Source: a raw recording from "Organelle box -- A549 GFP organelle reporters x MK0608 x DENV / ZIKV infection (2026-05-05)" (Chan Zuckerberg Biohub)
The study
Live human lung adenocarcinoma cells (A549) carry one GFP organelle marker and one mCherry virus reporter. Wells combine the viral replication inhibitor MK0608 or its solvent DMSO with no infection, dengue (DENV) or Zika virus (ZIKV).

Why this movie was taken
It is one of 16 fields of well D2, uninfected with DMSO vehicle, a control; fields may overlap. Top left: GFP-G3BP1, a stress granule marker (maximum projection, perhaps not the cells' full depth). Top right: label-free phase, one plane. Bottom left: mCherry pAL40, a DENV infection sensor; from general knowledge, such sensors are anchored in the endoplasmic reticulum and enter the nucleus when cut by viral protease. Bottom right: merge, GFP green, mCherry magenta. Spinning-disk confocal, 0.353 µm per pixel; 4 frames at 0, 6, 12 and 18 h after the first, so events between frames are unseen. Fluorescence is reduced in size, with gamma 0.7 and fixed contrast; the brightest parts can saturate. No correction for bleaching, drift or focus was added.

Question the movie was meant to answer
Without virus or antiviral, how do the cells, the G3BP1 signal and the sensor signal look over 18 h, and does anything change?

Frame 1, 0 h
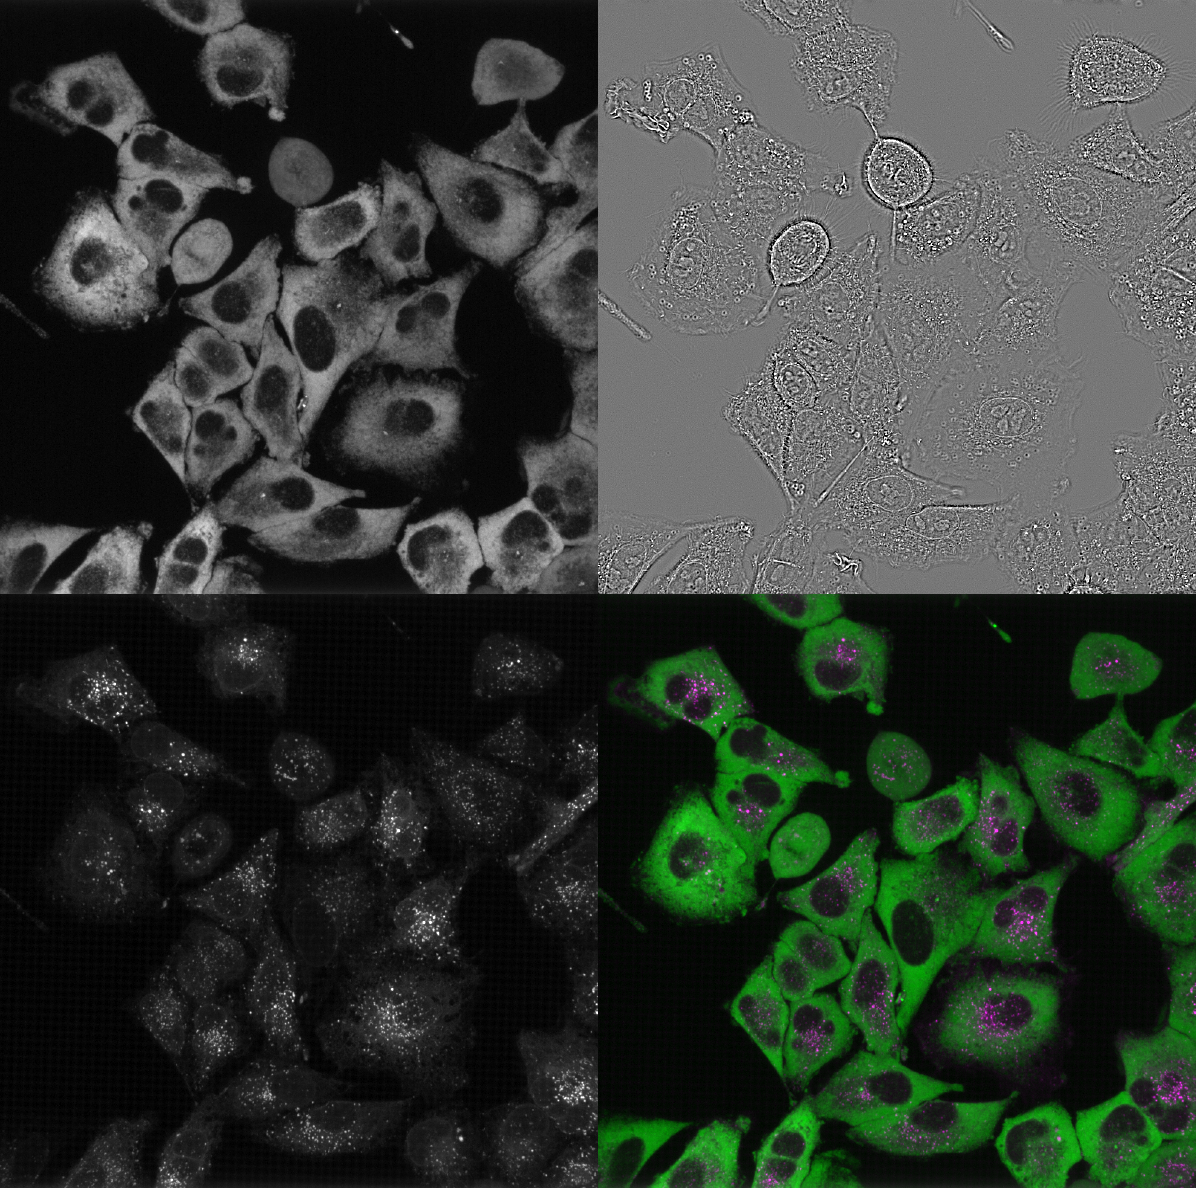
These uninfected A549 cells look unstressed and are the baseline for the virus and drug wells. G3BP1 is an RNA-binding protein that normally stays dispersed in the cytosol; when translation initiation stalls and untranslated mRNA accumulates, it condenses with that RNA into stress granules. Here GFP-G3BP1 fills the cytoplasm smoothly and is kept out of the interphase nuclei, with only a few tiny specks and no clear field of granules. Its level varies between cells, from differences in expression, thickness or both.

The sensor should stay tethered to ER membrane until DENV protease frees its nuclear-going part. No nucleus is filled with mCherry, as expected without protease. Faint rims around some nuclei fit sensor on the envelope, which is continuous with the ER. Yet the signal is mostly puncta clustered beside nuclei over a faint cytoplasmic haze, rather than a clean ER network. These are probably lysosomes or related compartments, where mCherry survives degradation, though sensor aggregates are possible. Dots overlying nuclei may simply lie above or below them.

Most of the roughly 36 cells are spread and touching, and several have lobed or multiple nuclei. Three rounder cells, with thin fibres to the substrate, lack a G3BP1-free nucleus; they are probably in mitosis, when envelope breakdown lets cytosolic protein mix throughout. One of them has a narrow band across its middle that excludes both G3BP1 and sensor, as a metaphase plate of chromosomes would. The coming frames test whether division, crowding or vehicle alone shifts either reporter.

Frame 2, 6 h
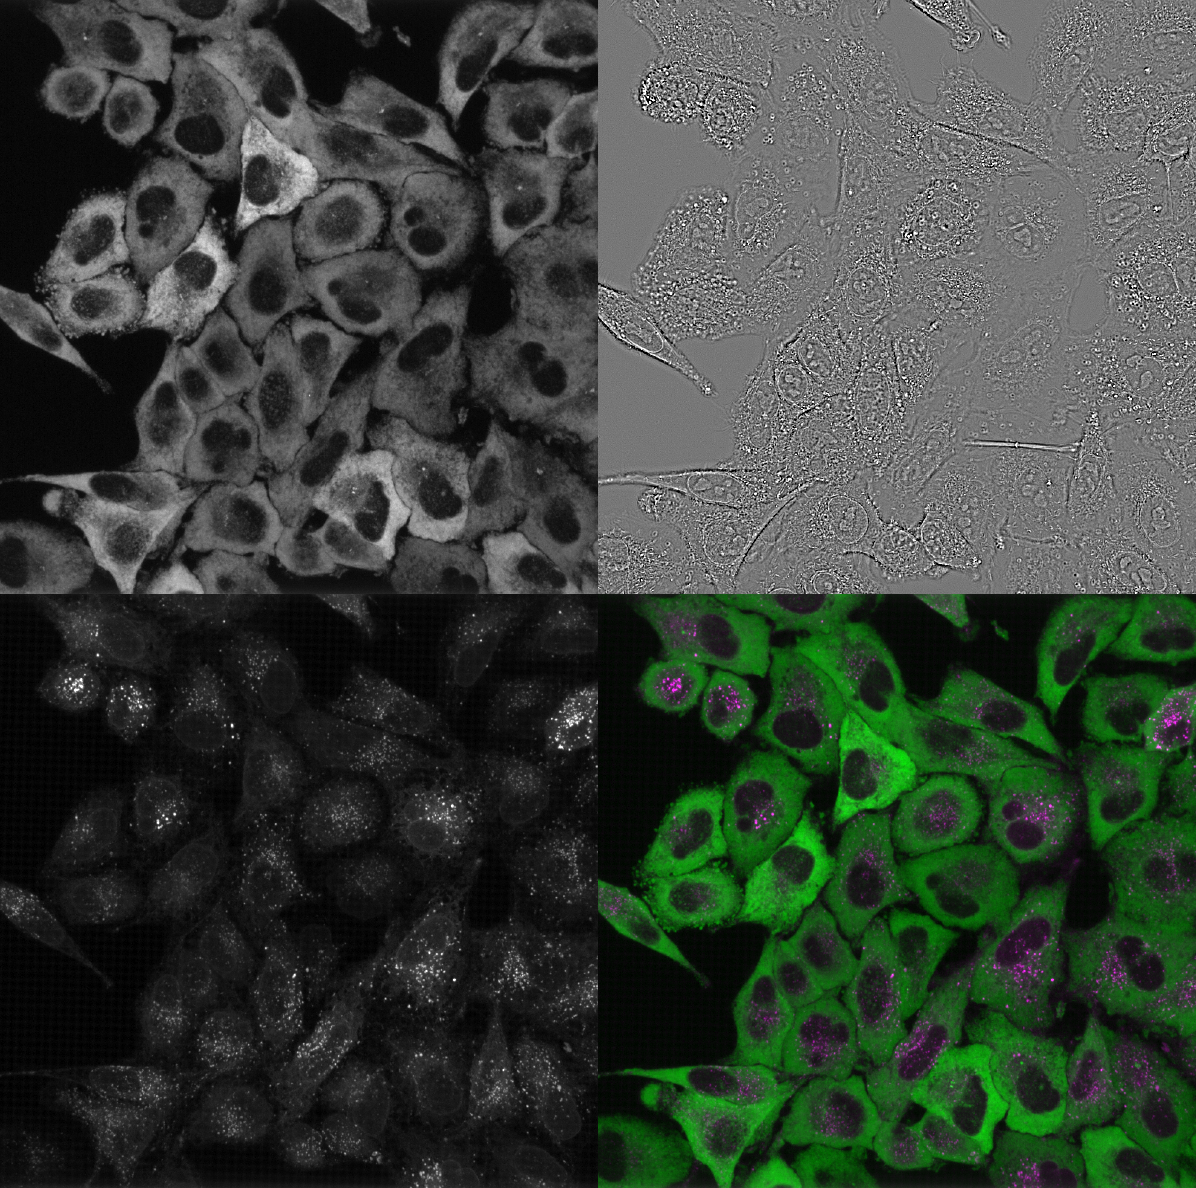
The cells are growing into a fuller sheet without a visible stress response. About 36 cells have become some 50, filling most of the central gaps. A549 cells usually double in roughly a day, so division alone probably cannot explain this gain; migration into the field likely contributes, whereas the view itself has barely shifted. The three rounded cells are no longer recognizable and every clearly seen cell has a G3BP1-free nucleus. That fits completed mitosis, but no division was captured. Two small, compact neighbours at the sheet's edge lie where a flat cell with two G3BP1-free nuclei and similarly bright puncta had been, and may be its recent daughters. Near them, two similar cells lie side by side where one broad G3BP1-rich cell had been, perhaps another daughter pair.

GFP-G3BP1 stays diffuse, with only sparse specks, so neither crowding nor vehicle has triggered obvious granule assembly. The typical signal is about a tenth dimmer, though a few cells are bright; bleaching, thinner spreading or a changed mix of cells could explain this. mCherry remains mainly punctate, dense in the compact pair and strongest in a cell entering at the field's margin opposite them, and fills no nucleus clearly, so there is no sign of sensor cleavage.

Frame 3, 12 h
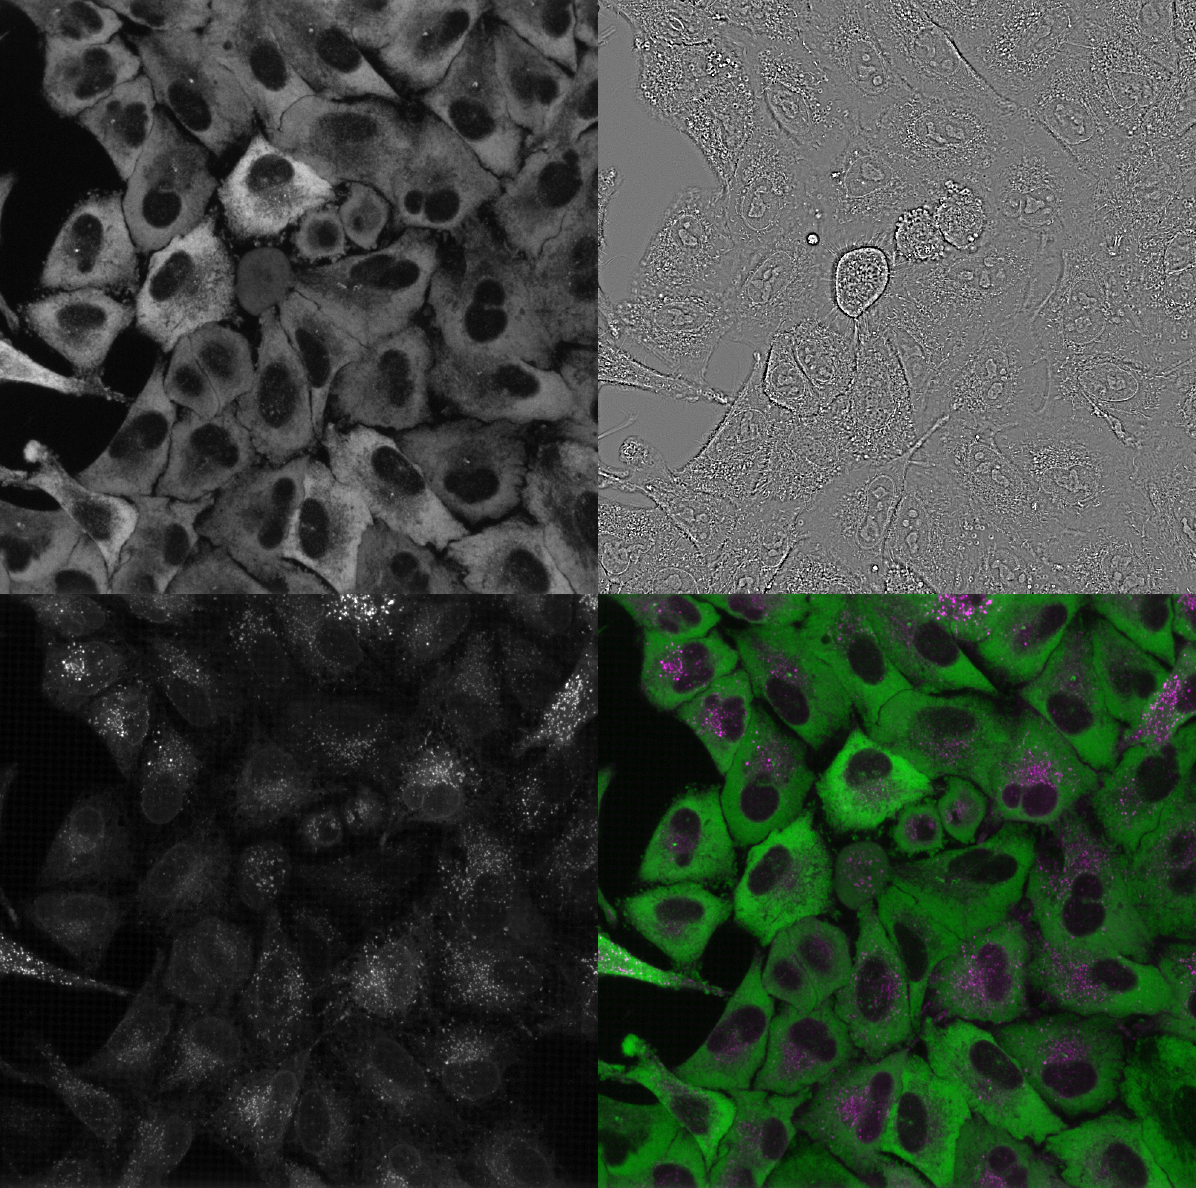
The untreated cells are still proliferating, and mitosis now shows more directly. Near the sheet's middle, a cell that was flat with a clear nucleus has rounded up, keeping a thin fibre to the substrate. GFP-G3BP1 fills it evenly at about half its earlier flat-cell brightness, and its mCherry puncta are scattered, as expected once the nuclear envelope breaks down and perinuclear organelles disperse. Beside it, a compact, granular cell has been replaced by two small cells with G3BP1-free nuclei, probably its daughters, though the split itself fell between frames. The compact pair at the sheet's edge has flattened and kept its dense puncta, supporting the idea that they were recent daughters.

Cells have spread into the upper and central gaps, leaving open substrate mainly on one side. The count has risen only slightly, from about 50 to the mid-fifties. G3BP1 remains diffuse apart from sparse specks, even in the rounded cell. No nucleus clearly fills with mCherry; faint rims around some nuclei remain, consistent with part of the sensor being on the envelope.

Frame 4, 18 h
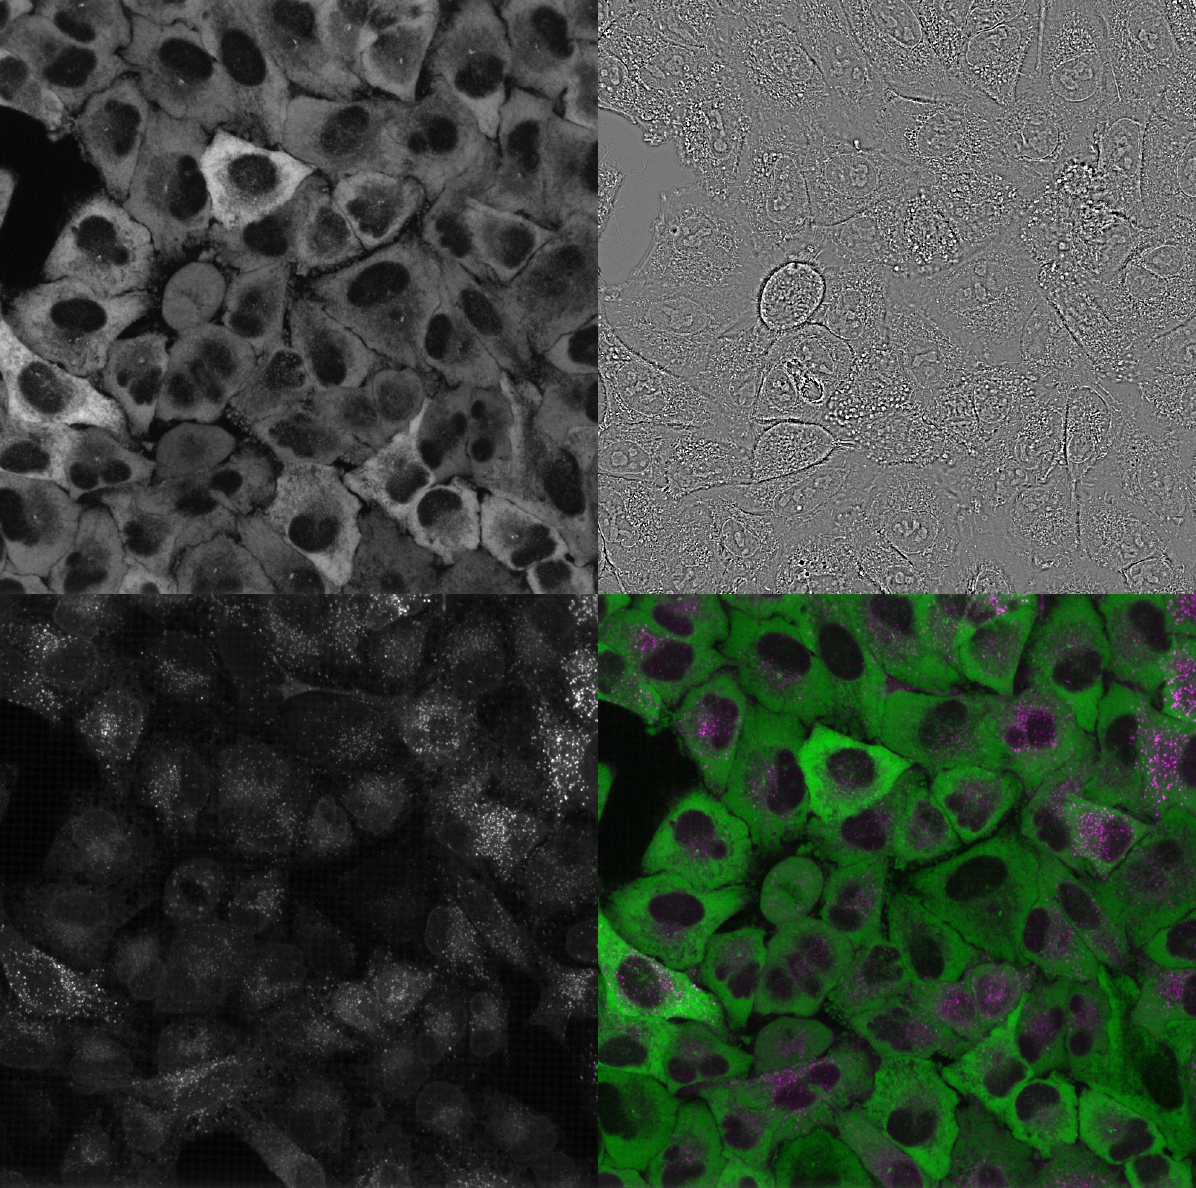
The untreated cells have kept dividing and spreading until the sheet is nearly confluent, with close to 70 cells. On the open side, the elongated, G3BP1-rich cell has flattened into the gap, leaving only a small patch of bare substrate. The two small cells seen at 12 h are larger and still adjacent, as expected of daughters re-entering interphase. Where the earlier rounded cell stood, two flat cells with clear nuclei now sit, probably its daughters. A new rounded cell lies beside them, where a G3BP1-rich flat cell had been. It is nearly twice as bright as the earlier rounded cell, and a band across its middle excludes both G3BP1 and sensor like a metaphase plate, so the neighbour has probably entered mitosis in its turn. Farther down, a second cell has drawn up without a clear nucleus and may also be mitotic. Two compact, sensor-rich cells replace one sensor-rich flat cell, probably another division.

Two neighbours that shared a sharp border in all earlier frames no longer show it. Elongated G3BP1-free pockets, ring-like in phase, lie between their nuclei instead; these are probably vacuoles or trapped fluid at the contact, and the cells may have fused or simply overlap.

GFP-G3BP1 remains diffuse with sparse specks, and mCherry stays mainly punctate. In one of the compact cells, haze and puncta lie across the nucleus, which its thickness could explain; no nucleus is cleanly filled. Over 18 h, growth and crowding thus produced neither obvious stress granules nor convincing nuclear sensor signal.

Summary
G3BP1 normally stays dispersed in the cytosol and condenses with untranslated mRNA when translation initiation stalls. The sensor should remain ER-tethered until viral protease releases its nuclear-going part. Without virus, neither switch visibly operated. At 0 h, about 36 A549 cells held diffuse GFP-G3BP1 outside their nuclei, with mCherry mostly in perinuclear puncta. Three rounded cells lacking a G3BP1-free nucleus were probably mitotic, one with a metaphase-like band. By 6 h there were roughly 50 cells, a gain probably needing migration as well as division, and GFP was typically about a tenth dimmer. At 12 h, a rounded cell with evenly mixed G3BP1 and scattered puncta lay beside two probable daughters, which had enlarged by 18 h. By then the rounded cell had given way to two flat cells, its probable daughters, and its G3BP1-rich neighbour had probably rounded in turn, with another metaphase-like band. Nearly 70 cells now formed a nearly confluent sheet. The cells therefore proliferated, spread and crowded together, nearly doubling in number, while G3BP1 stayed largely dispersed. No cell was caught splitting in two.

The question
Answered clearly for gross behaviour, partly for the reporters. All four frames show healthy-looking, spreading cells, with mitosis supported at 0, 12 and 18 h. G3BP1 remains diffuse with sparse specks, without a clear stress granule response. mCherry remains mainly punctate and fills no nucleus cleanly. Nuclear rims appear from the start and probably mark the envelope; haze over some nuclei, strongest in one compact cell at 18 h, could be overlying ER and puncta, though this is not proved. What changes is cell density, a modestly dimmer GFP, about 15% by 18 h, and weaker mCherry puncta, about 20% lower in typical contrast although not fewer in total. The same trends, of varying size, appear in other vehicle fields and in one MK-0608 field, so bleaching or spreading is likelier than a vehicle effect. Six-hour gaps could hide transient granules. One field cannot isolate a DMSO effect or show that either reporter can respond.

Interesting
1. *Punctate sensor.* Puncta dominate and vary greatly between cells. They probably mark mCherry persisting in lysosomes after ER turnover, with aggregation the alternative; red proteins of the mCherry type resist lysosomal proteases and can accumulate once cut from their partner (PMC10085801). Confidence is moderate. Test with LAMP1 and ER co-labelling, and by blocking autophagy or lysosomal proteases.

2. *Persistent G3BP1 differences.* One triangular cell appears to stay brighter than its neighbours from 6 to 18 h. This suggests stable expression differences, which could alter each cell's granule threshold. The brightness difference is fairly certain, the consequence speculative. Track lineages, quantify total GFP and G3BP1, and apply graded arsenite.

3. *A lost cell border.* Two neighbours keep a sharp common border from 0 to 12 h; at 18 h it is no longer visible, and G3BP1-free pockets with ring-like phase structures lie between their nuclei. Vacuoles, fluid trapped at the contact, fusion or overlap could explain this. The change is clear, its cause is not. Use membrane and DNA labels with z-stacks and frames every few minutes; the same labels would show whether the lobed or multiple dark areas in many other cells are nuclei.

